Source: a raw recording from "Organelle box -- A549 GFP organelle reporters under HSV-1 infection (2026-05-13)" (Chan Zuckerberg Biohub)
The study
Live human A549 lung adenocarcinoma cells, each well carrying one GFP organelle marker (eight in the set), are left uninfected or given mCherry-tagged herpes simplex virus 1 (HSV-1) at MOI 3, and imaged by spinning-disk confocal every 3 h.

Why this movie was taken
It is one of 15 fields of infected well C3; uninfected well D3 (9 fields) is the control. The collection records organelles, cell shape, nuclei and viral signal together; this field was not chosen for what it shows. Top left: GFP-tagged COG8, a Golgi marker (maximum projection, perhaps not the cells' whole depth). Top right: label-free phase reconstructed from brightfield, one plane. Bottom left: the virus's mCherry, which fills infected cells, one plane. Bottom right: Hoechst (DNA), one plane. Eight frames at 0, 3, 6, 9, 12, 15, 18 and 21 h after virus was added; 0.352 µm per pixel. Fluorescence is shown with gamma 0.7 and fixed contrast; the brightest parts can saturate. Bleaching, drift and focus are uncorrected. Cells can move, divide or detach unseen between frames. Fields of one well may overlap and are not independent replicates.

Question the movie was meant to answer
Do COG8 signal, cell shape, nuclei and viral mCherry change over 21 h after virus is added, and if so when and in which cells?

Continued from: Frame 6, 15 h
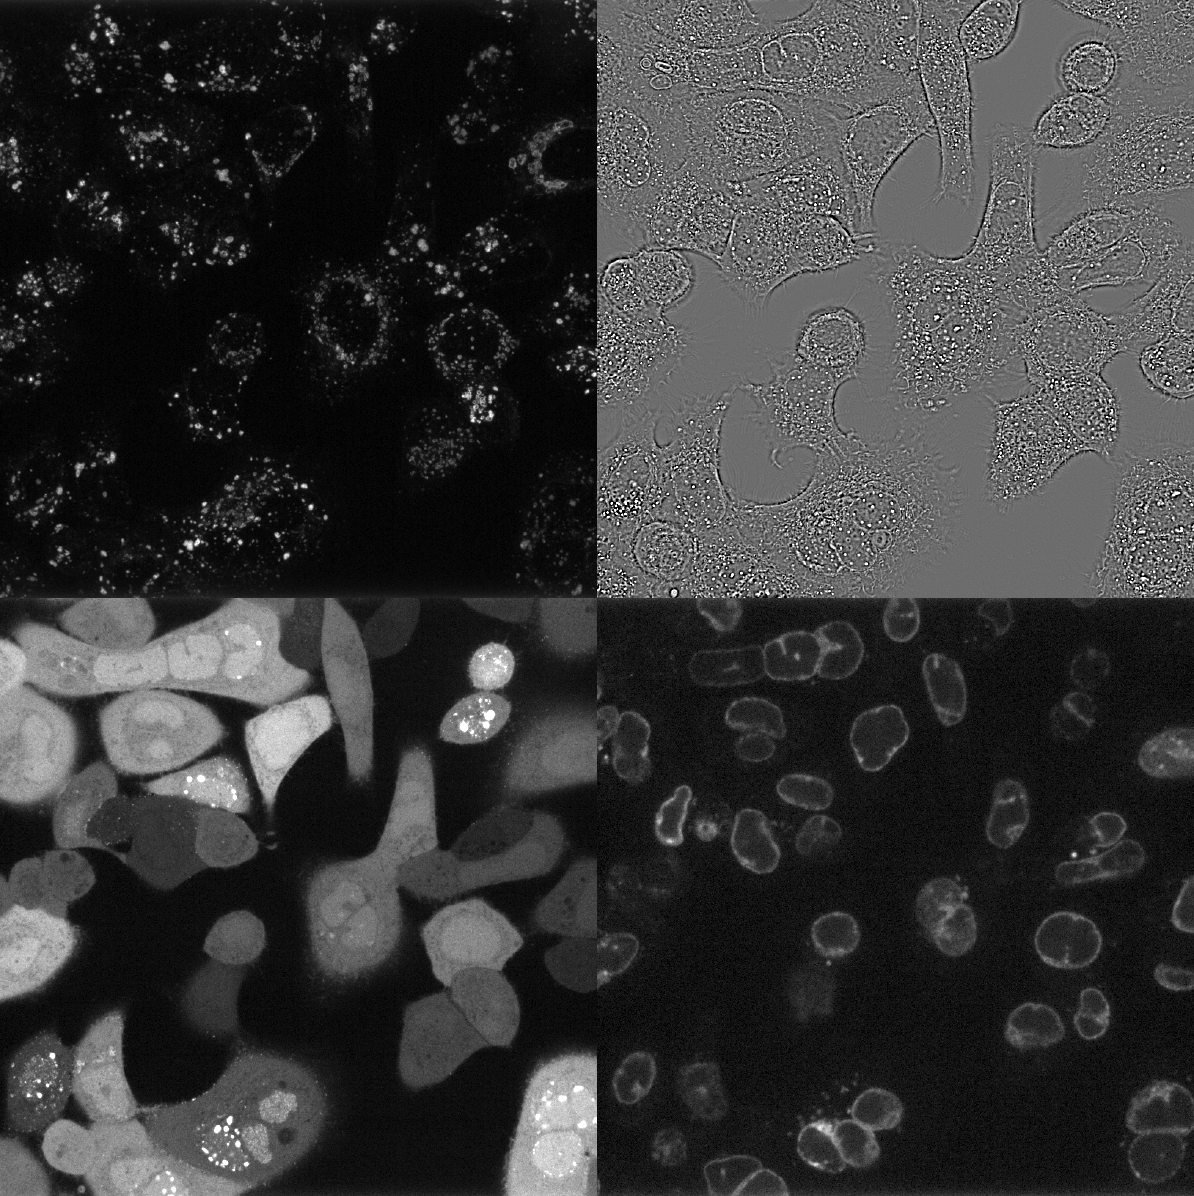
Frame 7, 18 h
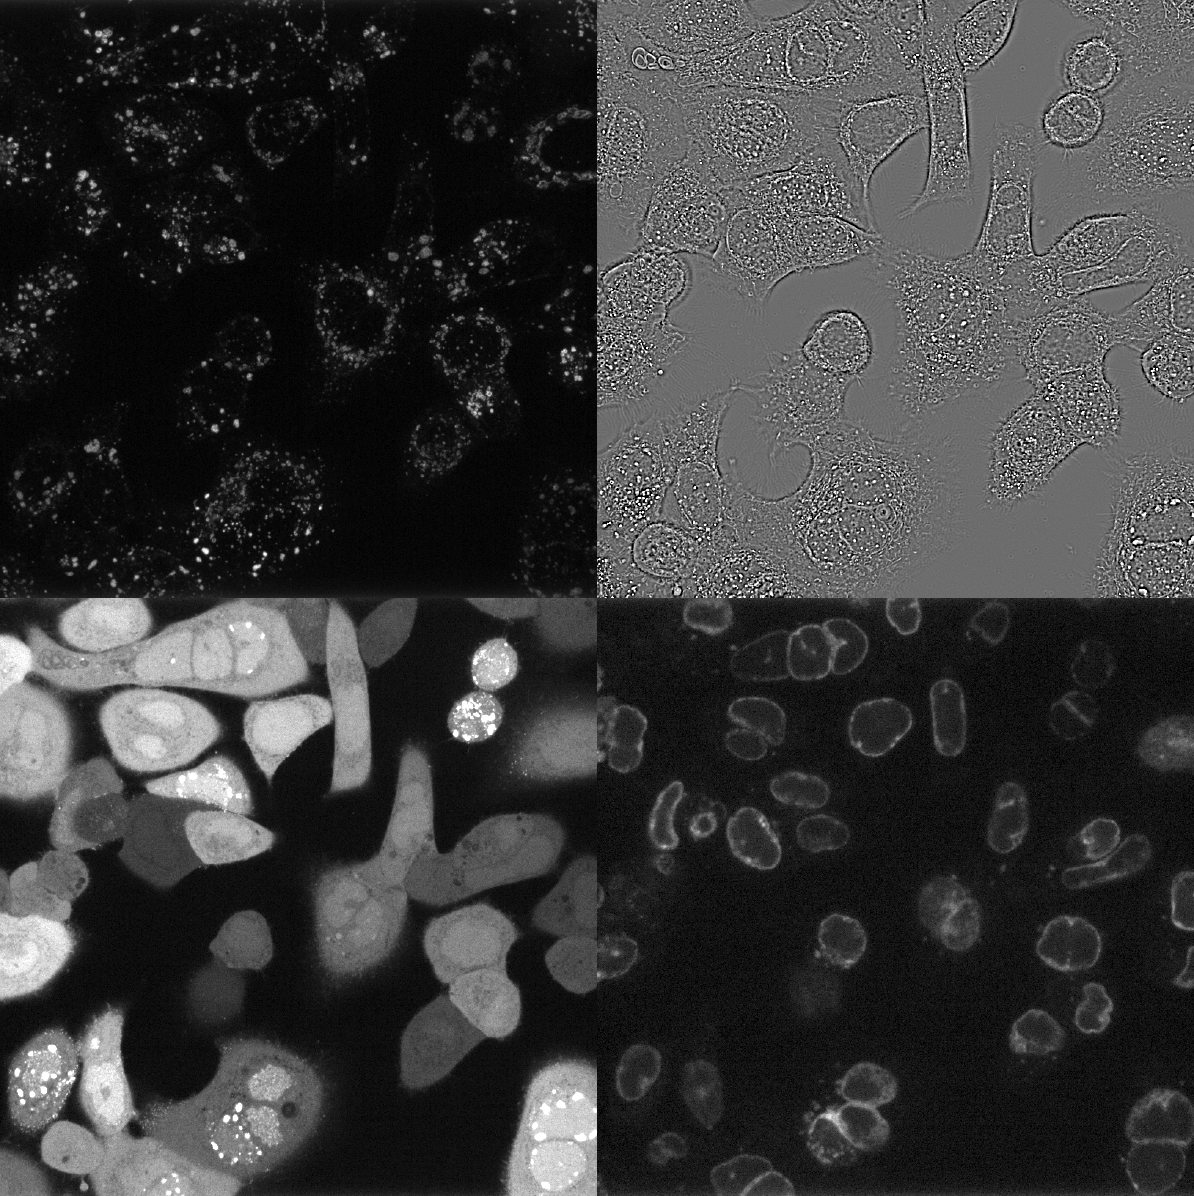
Infection is now in a late phase where many strong expressers slow while late starters surge; several cells along the left still brighten by over a third. The wedge-shaped cell left of the central gap roughly triples its mCherry, yet the dim cell against it rises only slightly. That sharp border argues against fusion there, and low genome input could explain the laggard. The lower-centre rounded cell is a different case: it is the formerly triangular cell, among the first to express, and its mCherry has stayed flat since 15 h, so its expression has probably stalled after nuclear takeover.

In the lower-right late starter, mCherry nearly doubles and its compact COG8 cluster begins to loosen, supporting a lag before Golgi breakup. The cell at the upper-right edge keeps its COG8 in a crescent around the nucleus, but the crescent has broken further into separate rings, so fragmentation there precedes wide dispersal.

In the top multinucleate cell, the nuclei pack closer as its trailing end narrows, probably through microtubule motors and contraction. The second upper-right cell has rounded up, with more mCherry spots, but retains its mCherry, so lysis is still not evident.

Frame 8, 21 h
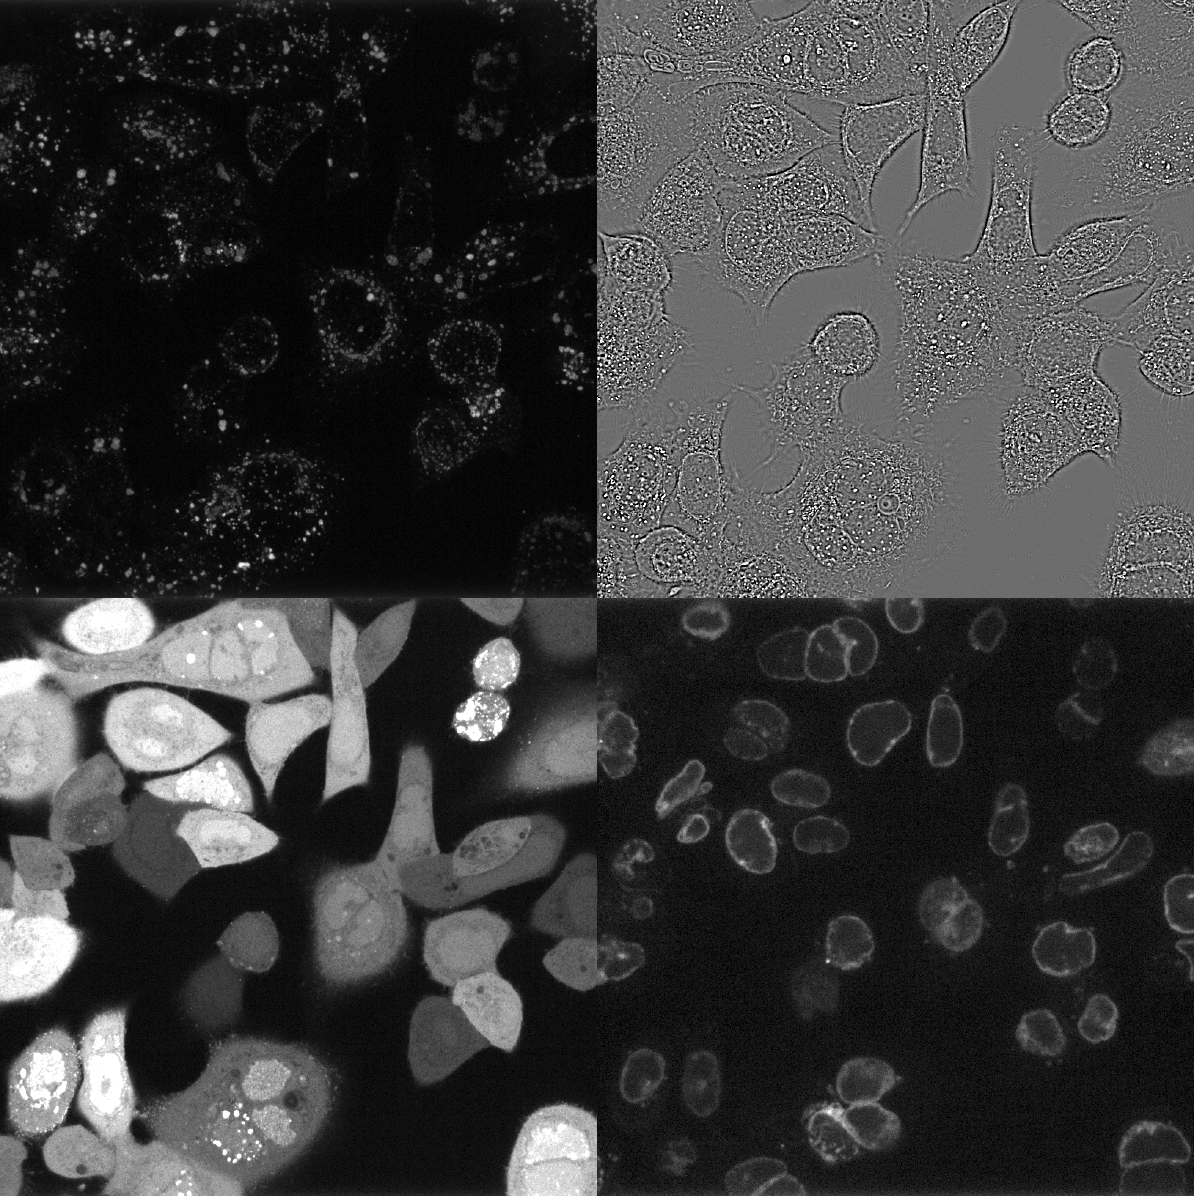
By 21 h infection has reached a sustained late state: cells keep making viral protein and retain it, so their membranes hold and few have been lost. mCherry rises again in the wedge-shaped cell and several cells along the left, while the dim cell against the wedge still lags, so infection stays asynchronous. In the right-hand pair, an oval cell with dark vacuole-like bodies now clearly outshines the cell it lies on or in. That sharp border argues against fusion.

The upper-right edge cell's COG8 crescent has thinned further into separate rings and dots, though most still lie beside the nucleus, and the lower-right late starter keeps a loose cluster. Late expression thus delays full Golgi dispersal. The dim, rounded lower-centre cell does not fit that delay: it expressed early, its Golgi fragmented early, and its fine dots now lie all around the nucleus.

The two-nucleus cell in the lower-right corner retracts, leaving fine fibres. The upper-right rounded pair accumulates larger mCherry deposits, perhaps aggregates, without releasing its signal. COG8 is dimmer overall; bleaching could contribute, but the brightest COG8 signal is down by about two-thirds since 0 h, against roughly a quarter in uninfected fields, so dispersal or loss of Golgi COG8 probably adds to it.

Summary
HSV-1 turns the nucleus into a viral replication factory, then cells remodel their Golgi, shape and boundaries around it. At 0 h, A549 cells form a nearly continuous sheet, with mostly compact juxtanuclear COG8 and interphase nuclei. At 3 h, Golgi and edges shift slightly, without clear viral mCherry. By 6 h a subset expresses weak mCherry; chromatin margination and Golgi breakup begin in some of these cells, two groups have probably already fused, and retraction and rounding reach mCherry-negative cells too. By 9–12 h, mCherry rises steeply and nuclei clear into chambers, probably replication compartments, with chromatin at the rim. COG8 becomes scattered dots, some rounded cells re-spread, and the central pair and the large bottom cell probably fuse with neighbours. From 15 to 21 h, late starters catch up while many other cells slow, and a few stay dim; septa vanish in some nuclei and late starters mostly lose Golgi compactness last. Most cells retain mCherry at 21 h, so infection has not produced widespread lysis.

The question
All four readouts change. mCherry becomes detectable at 6 h in a subset (about 13% of the field's area), most visibly in the triangular and granular central cells and at the lower corners, and in nearly every cell by 12 h. Chromatin margination starts in a few cells at 6 h and is widespread by 9–12 h. COG8 fragments from 6 h, is mostly dispersed by 12 h, and is delayed in several late starters. Shape changes clearly by 6 h, even in cells without detectable mCherry, and partly reverses by 12 h. Three fields of uninfected well D3 show none of this: cells stay spread, divide and multiply, Golgi stay compact and mCherry stays absent. Two other fields of the infected well follow the same order. Brightest COG8 falls by about two-thirds here but only about a quarter in two measured control fields, so bleaching is not the whole cause of dimming. The link to infection is therefore strong, but there is one well per condition, sampling is every 3 h, and causal order inside a cell remains inferred.

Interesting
1. Nuclei apparently sharing one cytoplasm in the large bottom cell differ: one holds bright mCherry spots, while its pair is granular. The spots were present at 9 h, before the probable fusion, and persist to 21 h, so each nucleus may keep the stage or structure it had reached. Confidence is moderate, because overlap could mimic sharing. Photoactivating a cytoplasmic protein would test continuity; ICP8 and capsid staining would stage each nucleus.

2. In the right-hand pair, a vacuolated oval cell lies on or in its neighbour. It has about half its neighbour's mCherry at 15 h and one and a half times as much at 21 h, beside a crescent-shaped nucleus. This could be cell-in-cell invasion, with viral expression continuing inside. Confidence is low to moderate; z-stacks with membrane dye and ROCK inhibition would test it.

3. Retraction at 6 h precedes detectable mCherry in many cells and partly reverses by 12 h. It is absent from the uninfected fields, so imaging alone is unlikely to cause it; early viral activity, paracrine stress or something in the inoculum could. Confidence is high for the change, low for its cause. UV-inactivated virus and conditioned medium would separate these.

